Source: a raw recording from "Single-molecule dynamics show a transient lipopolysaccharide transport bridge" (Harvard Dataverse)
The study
The authors dye-labelled one subunit at a time (LptA, B, C, D or E) of the machine that carries LPS from the inner to the outer membrane, and filmed single molecules in bacteria (inferred to be live Escherichia coli). Other sets include arabinose induction of LptC variants or an LptC-LptA fusion, and LpxC inhibition, with controls.

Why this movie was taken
It is one of many recordings made to track the subunits, here LptA, the periplasmic subunit, in untreated cells; no stimulus is recorded. Yellow to white is labelled LptA (tag and dye unknown) in TIRF, which lights only the cell side next to the coverslip. Blue is cell bodies from one inverted phase-contrast still taken about 28 s earlier and repeated in every frame, so it cannot show change and may be offset. Shown are the first 150 of 500 frames, 0.10 s apart, 0 to 15.2 s; a spot-rich 30.7 µm crop, 0.080 µm per pixel, lightly smoothed, static background subtracted, fixed contrast, no bleach or drift correction. Spots may vanish by bleaching, blinking or leaving the lit zone; some may be dye on the glass. Brightness and spot counts are not comparable between movies.

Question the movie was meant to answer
Where do labelled LptA spots lie relative to the cells, and how does each behave over time, in position and in persistence?

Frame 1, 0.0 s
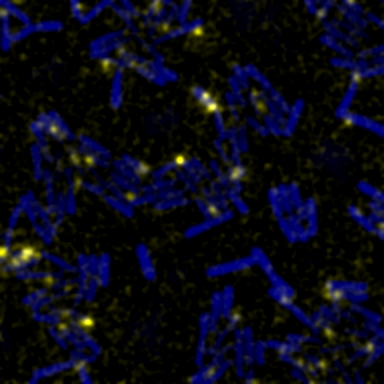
LptA is the periplasmic part of the machine that carries newly made LPS to the surface of these rod-shaped, apparently live E. coli. From other work, LptB2FG uses ATP to pull LPS from the inner membrane and pass it to LptC, and LptA's β-jellyroll domains then form a bridge to LptDE in the outer membrane, so LPS's greasy acyl chains cross the watery periplasm shielded (PMC8727689). This movie probes whether LptA stays docked in such bridges or comes and goes. A free periplasmic protein should cross much of a cell within 0.1 s and blur, whereas bridged LptA, tied to both envelope layers, should give a compact, slow spot.

At the start, labelled LptA appears as sparse puncta: one short cell at the tip of a chain carries two bright foci, one along its body and one at the end that touches its neighbour; a compact focus sits at the edge of a packed group, and many cells show none. Because detection probably captures only some LptA, dark cells need not lack bridges. Fainter, hazier patches over other cells could be moving molecules, out-of-focus ones or several overlapping. Foci at cell margins could be envelope LptA or dye on the glass, given the possible offset of the cell image. One frame cannot show which foci are bound; persistence and movement will test that.

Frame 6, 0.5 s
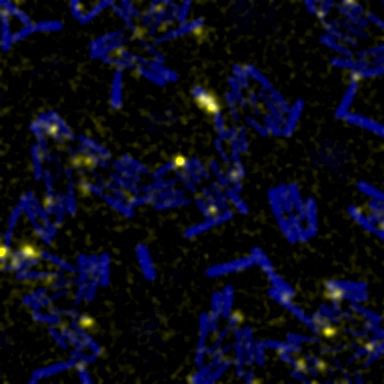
Over half a second, labelled LptA shows two behaviours: some foci hold position, while others move or last only a frame or two. The compact focus at the edge of the central packed group stays put throughout, as do a neighbouring pair on the adjoining group. Free periplasmic LptA should not stay compact this long, so these fit molecules held in bridges, though dye on the glass could look the same, particularly at a cell edge.

In the short cell at the chain tip, the focus at the end touching its neighbour persists while the separate focus along the body dims at 0.3 s, then flares and merges with it into an elongated patch at 0.4 to 0.5 s. This probably reflects mobile LptA beside a slower molecule, or several blinking molecules. In the upper group, one spot brightens only at 0.1 s, and another persists to 0.4 s before vanishing. Either could be a molecule briefly slowing or binding, but bleaching, blinking or leaving the lit zone could also end it, so disappearance alone does not show bridge disassembly.

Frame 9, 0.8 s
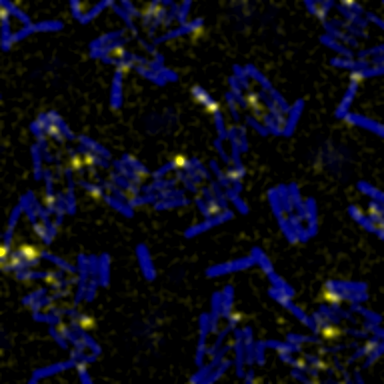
Some LptA stays anchored over these 0.3 s while other signal redistributes within about a cell length, supporting a slow and a mobile population. The short cell at the chain tip keeps its focus near one end, while the elongated signal beside it shrinks to a weaker, separate patch by 0.6 s that remains along the body. This fits a retained molecule next to a more mobile one, although blinking could also dim the patch.

At the near end of the central packed group, LptA appears as one focus at 0.6 s, two about 1.6 µm apart at 0.7 s, and only faint signal at 0.8 s. Two brief visits or one molecule moving during the exposure would both fit. In the upper group, a haze at 0.7 s gives way to a small spot, perhaps LptA slowing down.

The pair of foci holds position while its brightness fluctuates, so dimming alone need not mean release. The edge focus is still fixed, and dye on the glass remains possible.

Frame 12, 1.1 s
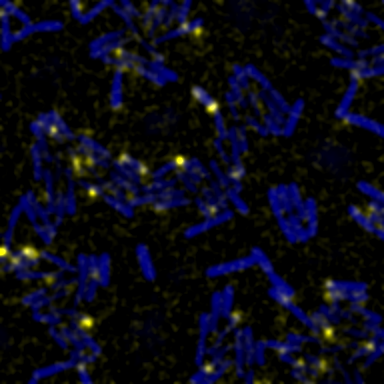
Labelled LptA keeps switching between brief, compact appearances and diffuse signal, while a few molecules stay anchored. In the packed group between the persistent pair and the edge focus, a bright spot appears at 0.9 s and dims at 1.0 s. By 1.1 s a weak focus remains near that site, with another about 1.8 µm away. That spot probably reports LptA pausing, perhaps docking, but blinking, or a second molecule entering the lit zone, would look similar.

On the lower side of this group, hazy signal tightens into a compact focus by 1.1 s after shifting only about 0.2 µm, as expected if LptA slows within the envelope. In the short cell at the chain tip, the focus at the junction end stays fixed while the weaker signal gathers at the opposite end, consistent with mobile LptA in the same cell.

The pair dims and its left member elongates, so it may contain several molecules or limited motion rather than two rigidly held bridges. The unmoving edge focus still cannot be distinguished from dye on the glass.

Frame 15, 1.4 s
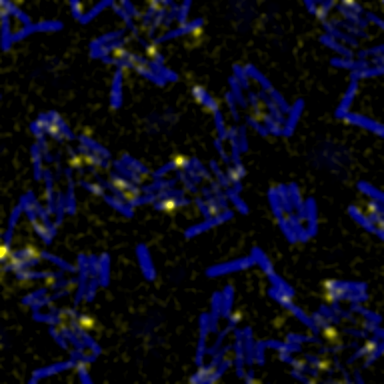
A long-held LptA focus is lost in the short cell at the chain tip, while elsewhere LptA keeps making short stops. The focus at this cell's junction end, present since the start, is still close to its earlier brightness at 1.3 s and then drops by about three quarters within one frame, leaving only faint haze at 1.4 s, although signal remains at the opposite end. A single abrupt step fits one dye bleaching or blinking off, or one LptA let go from a bridge; nothing here separates these.

On the lower side of the packed group, the focus that had tightened by 1.1 s spreads along the cell and is weak by 1.4 s, so that LptA probably paused only briefly. The two weak foci 1.8 µm apart are also gone by 1.3 s. Conversely, farther along the group, faint elongated signal is followed by a spot that appears at 1.3 s and brightens in place, perhaps a molecule being captured.

The persistent pair stays put, its left member compact again by 1.3 s, which favours limited local motion or blinking over departure.

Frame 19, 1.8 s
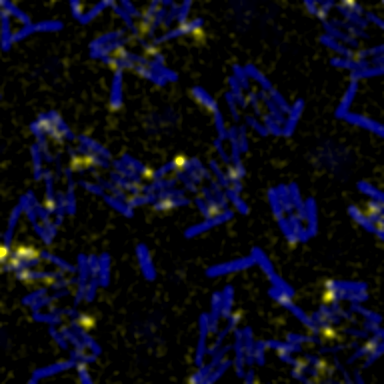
LptA keeps cycling between compact stops and spread-out signal, and this interval shows both ends of such stops. The focus that appeared at 1.3 s along the lower side of the packed group stays bright and in place to 1.7 s, then becomes a weaker, broader patch at 1.8 s. In a neighbouring cluster, a focus that has kept its place since the start of the movie holds to 1.7 s before giving way to haze along the cells, so a longer hold ends here too. Because diffuse signal remains, regained mobility is a plausible reading, perhaps release from a docking site, but bleaching that unmasks dimmer molecules nearby would look similar.

Elsewhere LptA gathers: faint signal near the edge focus tightens into a bright spot by 1.8 s. Farther away, a spot visible from 1.6 s shifts roughly 0.5 µm in 0.2 s, less than free periplasmic diffusion would usually give and too much for a rigidly fixed bridge, so it may be LptA carried on a mobile membrane partner.

The pair persists, with signal now filling the gap between its members; the edge focus remains fixed.

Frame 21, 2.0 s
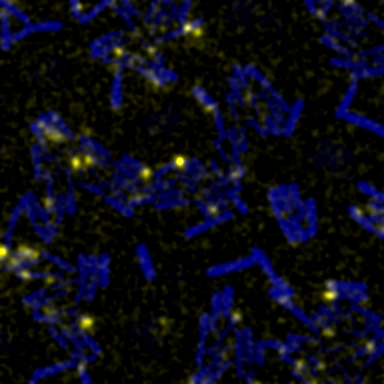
LptA keeps exchanging between compact stops and faint spread signal, and this interval shows that a gap in a focus need not mean departure. The spot that had tightened near the edge focus nearly vanishes at 1.9 s, then returns at 2.0 s within about 0.2 µm. Blinking of one retained molecule fits best, though a second LptA stopping close by is possible. By contrast, the patch left on the packed group's lower side is gone by 1.9 s, so that LptA has probably moved off or bleached.

In the upper group, signal beside an existing focus tightens into a second one about 0.8 µm away, perhaps LptA slowing or docking. The persistent pair separates into two clear foci again, favouring two long-held sites with transient signal between them over one molecule shuttling.

A faint spot appears at 1.9 s where no cell is outlined and stays to 2.0 s. This is probably dye on the glass, and shows that holding still is not proof of a bridge.

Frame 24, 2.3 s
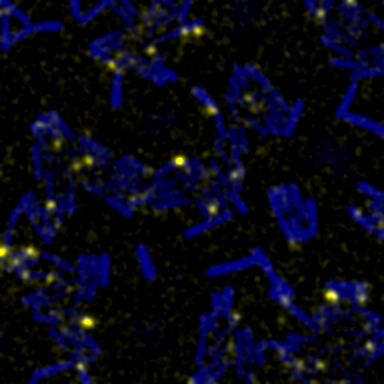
Labelled LptA alternates between two sites in the upper group while a nearby stop ends, so compact signal is not always continuous. One focus there is joined at 2.1 s by a second about 1 µm away, at a site that had also been lit from about 1.5 to 1.9 s; the first then fades and only the second stays bright at 2.3 s. Because both sites had been occupied together before, two molecules blinking or exchanging explain this better than one LptA relocating.

The spot near the edge focus, back since 2.0 s, drifts about 0.3 µm while dimming, then leaves only faint haze. That small drift fits loosely tethered LptA before it was lost. In the short cell at the chain tip, LptA brightens again at 2.3 s at the junction end that emptied at 1.4 s, so that loss was not final: a dye unblinked or another molecule docked. In the persistent pair, the left member drops sharply at 2.1 s and stays weak near its site, while the right one remains.

The off-cell spot holds still to 2.2 s and vanishes by 2.3 s. Stops of a few tenths of a second can therefore begin and end without any bridge. The edge focus is unchanged.

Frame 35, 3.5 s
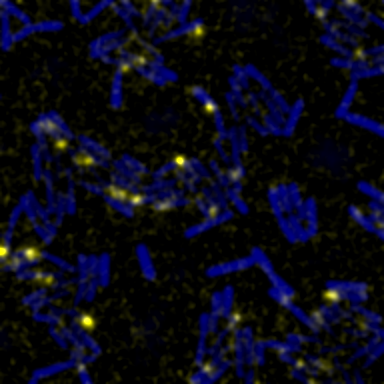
Longer observation separates lasting LptA sites from brief stops. Along the lower side of the packed group, faint signal at 3.1 s becomes a compact focus by 3.3 s that keeps its place at 3.5 s, while an elongated patch appears about 1.5 µm away. An LptA newly held beside another still sliding along the envelope would look like this, though blinking on is possible.

In the upper group, two sites about 1 µm apart vary unequally: both are bright at 2.8 s, then one dominates at 2.9 s and the other at 3.1 s. This fits at least two molecules blinking or exchanging better than one shuttling. Both blur by 3.3 s, so neither stop lasted.

The short cell at the chain tip holds LptA at its junction end again, within about 0.3 µm of the site emptied at 1.4 s, and the focus sharpens after 2.8 s. Bridged LptA would look like this, and the return to one place suggests a favoured site or a dye that had blinked off. The persistent pair's weak left member recovers by about 3.2 s, so its earlier fading was probably not permanent loss. The edge focus remains fixed and ambiguous.

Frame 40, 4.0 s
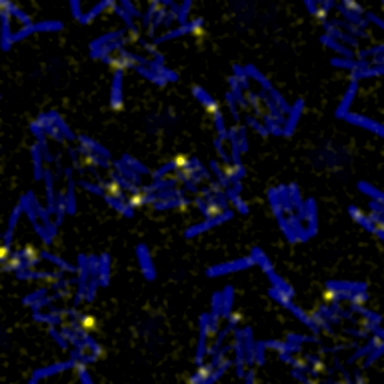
LptA is held more tightly at one site while nearby stops end. On the packed group's lower side, the elongated patch tightens by 3.6 s into a focus that peaks at 3.9 s, as if a sliding LptA had been captured, although two overlapping molecules with one bleaching would also fit. It then dims and shifts about 0.4 µm by 4.0 s, so the hold was probably loose. Its neighbour, compact since 3.3 s, does not move and now looks more like stable bridging.

In the upper group, LptA appears at a new site at 3.6 s, stays within about 0.3 µm to 3.8 s and leaves only haze by 3.9 s, another brief stop. Below it, signal builds at one cell's far pole from 3.7 s, perhaps LptA collecting or being retained there.

The short cell keeps its focus near one end throughout, which favours long-lived anchoring. The edge focus flickers in place, still ambiguous.

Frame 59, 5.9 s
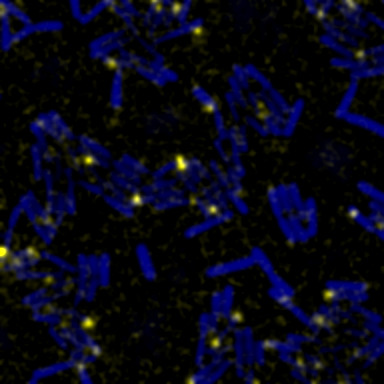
LptA separates further into held molecules and ones that wander or pause. On the packed group's lower side, one focus fades while drifting roughly 0.9 µm from 4.1 to 4.7 s and is gone by 4.8 s, still slower than free periplasmic LptA should be. It was probably loosely tethered to a mobile membrane partner. Its compact neighbour stays put through 5.9 s, as bridged LptA should. Two more spots about 1 µm apart brighten nearby at 4.5 to 4.6 s; one fades in place over the next 0.7 s, while faint signal flickers on near the other. They are probably brief stops or blinks.

In the upper group, the polar signal fades by 4.6 s, so LptA was not lastingly retained there. The short cell's focus is strong to 5.5 s apart from a brief dip, drops to about half within a frame or two, and is partly back at 5.9 s. This fits blinking or replacement, so its long-lived anchoring may involve several molecules. The edge focus holds, but it elongates from about 5.7 s as a second spot appears about 0.5 µm away, probably another LptA arriving.

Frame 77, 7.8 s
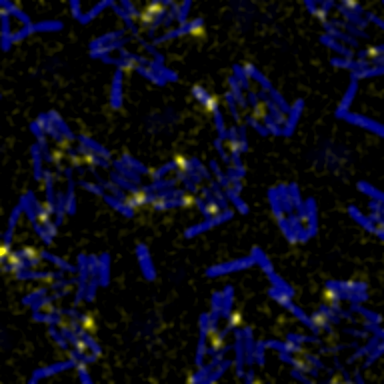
LptA in the short cell is not one rigidly anchored molecule. Its end focus is joined by a brighter mid-cell spot from 6.4 s, the signal stretches along the cell at 6.8 s, two foci shine at 7.1 s, both fade by 7.4 s, and signal near the original end is the stronger again at 7.8 s. This fits several LptA molecules moving and stopping repeatedly, with the end as a favoured site, and weakens the earlier reading of steady anchoring there.

On the packed group's lower side, the compact focus in place since 3.3 s holds to 7.7 s, about 4.4 s in all, then becomes a dimmer, elongated patch by 7.8 s. LptA may have been released and begun sliding, but bleaching beside newly arrived molecules would look similar; a neighbour about 1 µm away had already appeared briefly at 7.1 to 7.2 s. Farther along, broad signal at 6.5 s tightens into a focus at 6.7 s and is found near that place, unevenly bright, to 7.8 s, probably LptA being held or repeatedly rebinding, while the next focus stays fixed.

The edge focus's companion stays unevenly visible beside it through 7.8 s.

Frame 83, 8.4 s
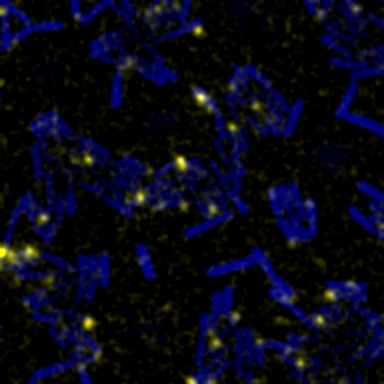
LptA in the short cell switches from holding at one end to spreading, then gathers elsewhere. The end focus lasts through 8.2 s, gives way to weak signal along the cell at 8.3 s, and a bright focus forms about 1 µm away, toward mid-cell, at 8.4 s. One LptA that let go and was held again would fit, as would one molecule bleaching while another stopped.

On the packed group's lower side, the elongated patch tightens by 8.0 s and stays compact to 8.4 s, but about 0.3 µm from where the focus had sat until 7.7 s, and it does not go back. A short slide ending in a new hold, or replacement by a neighbouring molecule, fits this better than LptA retained at the same spot throughout. Farther along, the LptA that looked newly captured weakens from 8.1 s, leaving a faint spot roughly 0.5 µm away, so any hold was brief.

In the upper group, a focus is compact only from about 8.0 to 8.2 s, another short stop. The pair's left member fades by 8.1 s while the right persists. The edge focus stays elongated, perhaps because a second LptA sits beside it.

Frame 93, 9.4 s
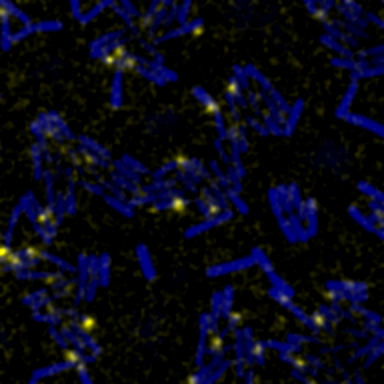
LptA in the short cell returns to the end it had favoured before. The focus toward mid-cell stays compact through 8.7 s apart from a dip at 8.5 s, fades at 8.8 s, and a bright one appears about 1 µm away at 8.9 s, within about 0.1 µm of the junction end occupied earlier. That site dims by 9.1 s and brightens again at 9.4 s, which suggests a blink or a second LptA held there. Repeated return to one place favours a docking site there over chance stops, though a blinking dye is not excluded.

In the upper group, a focus forms above the jutting cell by 8.7 s and drifts about 0.6 µm by 9.4 s. This slow creep fits LptA tethered to a mobile membrane partner. Two other spots have by then joined it, roughly 1 and 1.9 µm away.

On the packed group's lower side, the focus held since about 7.9 s gives way between 8.6 and 8.7 s to weak signal along nearby cells, by release or bleaching; the neighbouring focus stays fixed. The edge focus loses its elongation by 9.4 s, keeping a dimmer spot, which supports at least two dyes there, whether on LptA or on glass.

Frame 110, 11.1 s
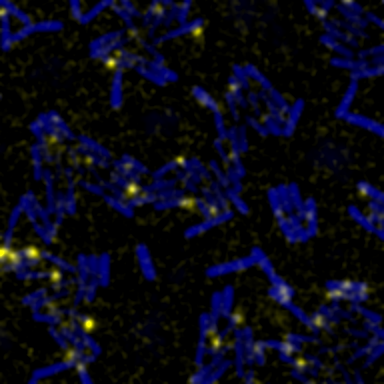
LptA keeps to a few long-held sites while its neighbours stop only briefly. Above the jutting cell, one of the three foci stays within about 0.3 µm of its mean place from 9.4 to 11.1 s, wandering out and back, as expected of LptA tethered in or near a bridge. The one above it flares at 10.0 s, is nearly gone by 10.3 s, flares once more at 10.6 s and fades, which is typical of a blinking or reoccupied site, while the third has faded by 10.2 s, so the gathering there was not a lasting cluster.

In the short cell, LptA spreads along the body at 9.7 s, gathers weakly near the same end at 10.2 s, and is only haze by 11.1 s, so this was another temporary stop.

Within the packed group, a bright focus builds from about 10.9 to 11.1 s where little was visible at 10.8 s, probably newly captured or unblinking LptA. On its lower side, the 9.4 s spot becomes a weak patch about 0.6 µm away, consistent with sliding, though replacement is possible; the fixed neighbour holds. The pair's left member reappears weakly at 9.7 to 10.0 s, favouring blinking or reoccupation. The edge focus persists, still ambiguous.

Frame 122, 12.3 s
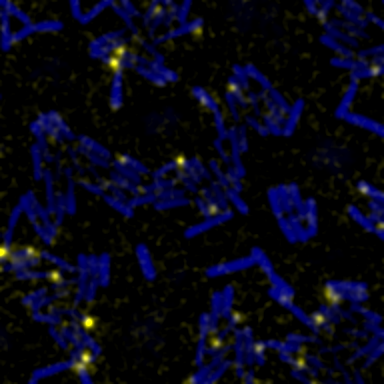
LptA shows one of its brightest, briefest holds beside its longest ones here. In the short cell, a focus flares at mid-cell by 11.3 s, stays within about 0.2 µm to 11.7 s, then falls to about a third of its peak by 11.9 s, leaving a faint focus at the same place that is still there at 12.3 s. Its brightness, well above most foci, suggests several LptA molecules close together, or one dye in a brighter state; stepwise bleaching or departure of most of them, with one left behind, could explain its end.

Within the packed group, the focus that appeared by 11.1 s shifts about 0.5 µm by 11.5 s and is haze at 11.7 s, so any capture was brief. Another focus then forms about 1.3 µm from the original site, peaks at 12.1 s and disappears by 12.3 s. LptA rebinding or a second molecule would both fit.

Above the jutting cell, the long-held LptA dims at 12.1 s but recovers in place by 12.3 s, favouring blinking over release. A second focus has joined it about 1 µm away, just as a focus held farther up since 11.5 s vanishes, possibly one molecule relocating. The lower-side neighbour and ambiguous edge focus stay fixed.

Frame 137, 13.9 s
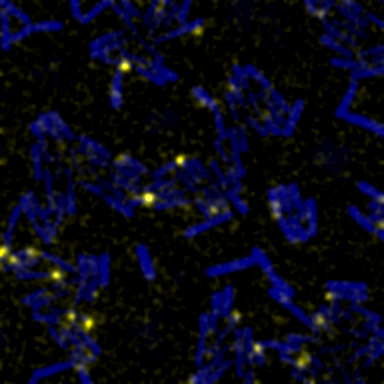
Above the jutting cell, LptA gives up its long-held site. Two foci there crowd side by side at 12.6 s, and one stays bright from 12.9 to 13.1 s. From 13.1 to 13.9 s the signal then shifts about 1.1 µm, in steps of no more than about 0.4 µm, dimming on the way and ending as a strong focus. LptA creeping on a membrane partner fits this gradual path, though a few molecules blinking at neighbouring sites could imitate it. Either way, "bridged" now looks less secure for this site than shared or loosely tethered occupancy. The jutting cell, which held little LptA for seconds, shows weak signal along its body from 12.9 s and a short-lived focus at 13.5 to 13.6 s.

Within the packed group, weak LptA signal lingers at one place from 12.9 to 13.4 s, stretches sideways, and by 13.7 s is a bright focus roughly 0.7 µm along, still there at 13.9 s. This is probably LptA slowing into a hold, although a second dye unblinking could explain the jump in brightness.

In the lower-left group, a new LptA focus lasts from 12.9 to 13.9 s beside an unmoving one, while another farther along disappears. The edge focus remains fixed and ambiguous.

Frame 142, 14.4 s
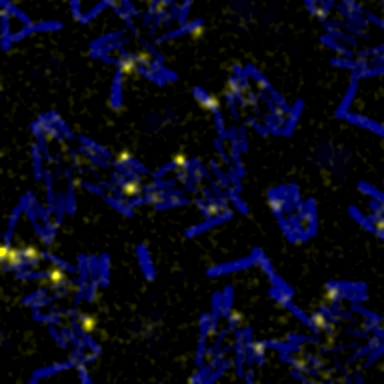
LptA switches sites within the packed group, but not as a clean single hop. The bright focus there at 13.9 s is replaced at 14.0 s by two dimmer ones about 1.6 µm apart; the newer then brightens and holds through 14.4 s. One LptA moving mid-exposure could give this shared brightness, but weak signal lingers at the old site to 14.2 s, so at least two molecules are likelier, one being captured or unblinking as another fades. A second focus, at the group's upper margin where weak signal had lingered, flares at 14.4 s.

Above the jutting cell, two foci show at 14.0 s, one of them back at the site held around 13 s; both are nearly lost at 14.1 s, and one returns within about 0.2 µm by 14.3 s, with weaker LptA some 1.5 µm away. Here LptA stays put between gaps, so several blinking or reoccupied sites fit better than further creeping.

In the short cell at the chain tip, haze tightens toward the junction end by 14.4 s, as expected if LptA slows. In the lower-left group, the newer focus fades by 14.3 s while its neighbour stays. The edge focus is unmoved.

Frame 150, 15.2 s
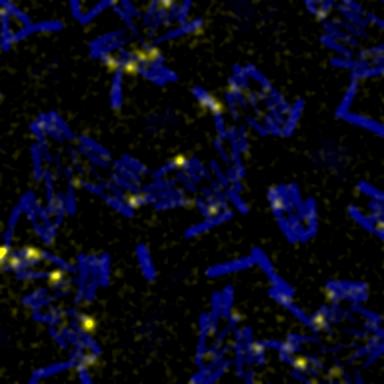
LptA ends the movie as it began, trading brief stops around a few fixed sites. Within the packed group, the focus held at 14.4 s is gone by 14.5 s; elongated signal builds about 1 µm away at 14.7 s, then tightens into a weak focus that stays to 15.2 s. LptA that let go, slid and was held again would fit, as would bleaching followed by a second arrival.

Above the jutting cell, brightness shifts to a site about 1.5 µm away at 14.7 to 14.8 s, then back by 14.9 s; by 15.2 s four foci coexist. Several LptA molecules blinking or exchanging explain this better than one shuttling.

In the short cell at the chain tip, LptA spreads at 14.5 to 14.7 s, regathers at the same end, then stretches again, so that end holds it only loosely.

The edge focus and two lower-left foci never move. Bridged LptA could do this, but so could dye on glass, so persistence alone cannot settle it.

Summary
LptA forms the periplasmic bridge that carries LPS from LptB2FGC in the inner membrane to LptDE in the outer membrane; that architecture is known from other work (PMC8727689). Here labelled LptA appeared as sparse foci that were either long-lasting or brief, plus diffuse signal along cells. At least six foci kept their sites from 0 to 15.2 s: the one at the packed group's edge, one near its lower side, two in the lower-left groups, and one at a cell end in each of two other groups. Others held for seconds, such as the pair's right member (to about 11 s), a lower-side focus (3.3 to 7.7 s) and another lower-left focus (from 11 s). Many more lasted only tenths of a second, such as the packed group's spots at 1.3 to 1.7 s and 14.0 to 14.4 s. Some shifted 0.5 to 1 µm over 0.2 to 0.8 s, perhaps while tethered to a mobile membrane partner.

The short cell at a chain tip lost its junction-end focus at 1.4 s, regained it from 2.3 s, and had signal there again at 8.9 and 15.2 s. Loss was therefore not final at that site, through blinking or reoccupation. Overall cell signal fell by about a fifth, mostly in the first 5 s, as uncorrected bleaching would give; no biological trend stood out.

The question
Partly answered. Most LptA foci lie on or beside cell outlines, along bodies, at ends and where cells touch, with many cells dark at any moment. The possible offset of the cell image prevents finer placement. Persistence spans a few frames to the whole movie: compare 0.0, 4.0 and 15.2 s for fixed foci, and 14.0 to 14.5 s for a brief stop. About 40% of the brightest foci at one moment have a bright focus within 0.24 µm 5 s later, against about 1% by chance. Position ranges from fixed, through slow drift (8.7 to 9.4 s), to spreading and regathering (6.4 to 8.4 s).

By the same measure, two other untreated LptA recordings gave 44 and 49%, one LptD recording 77% and one LptC recording 19%. LptA thus falls between an outer-membrane and an inner-membrane partner, as expected if part of it is tied to the slow outer membrane. In other work a bridge across the envelope passes the restricted mobility of outer-membrane proteins to inner-membrane ones (PMC5852019). With single LptC and LptD recordings, this is only suggestive.

What ends each stop remains unclear, because release, bleaching and blinking look alike. Most of the longest-lived foci sit at cell ends or margins. A still spot off any cell (1.9 to 2.2 s), and a fainter off-cell one that recurs in place, show that stillness does not prove bridging.

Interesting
1. LptA returns to one end of the short cell, where it meets its neighbour (0.0, 4.0, 8.9 and 15.2 s), and is bright there for nearly three quarters of the movie. This could mark a lasting docking site that successive molecules use, or one blinking dye. Moderately sure of the recurrence, unsure of the cause. Test: two-colour imaging with LptD or LptB, plus dye-blinking controls in fixed cells.

2. Weak LptA signal stays where cells meet, such as the chain junction, where a dim focus holds one place in nearly every frame. Bridges may persist at young poles, or two adjoining envelopes may simply add signal. Low confidence. Test: map foci against a division marker and a membrane dye in well-separated cells.

3. A lone rod below the packed group shows only faint signal in a few late frames, while the short cell is repeatedly occupied. Cells may differ in LptA level, labelling or bridge number. Low confidence, from so few cells. Test: count foci per cell over longer recordings, alongside total LptA and labelling efficiency.

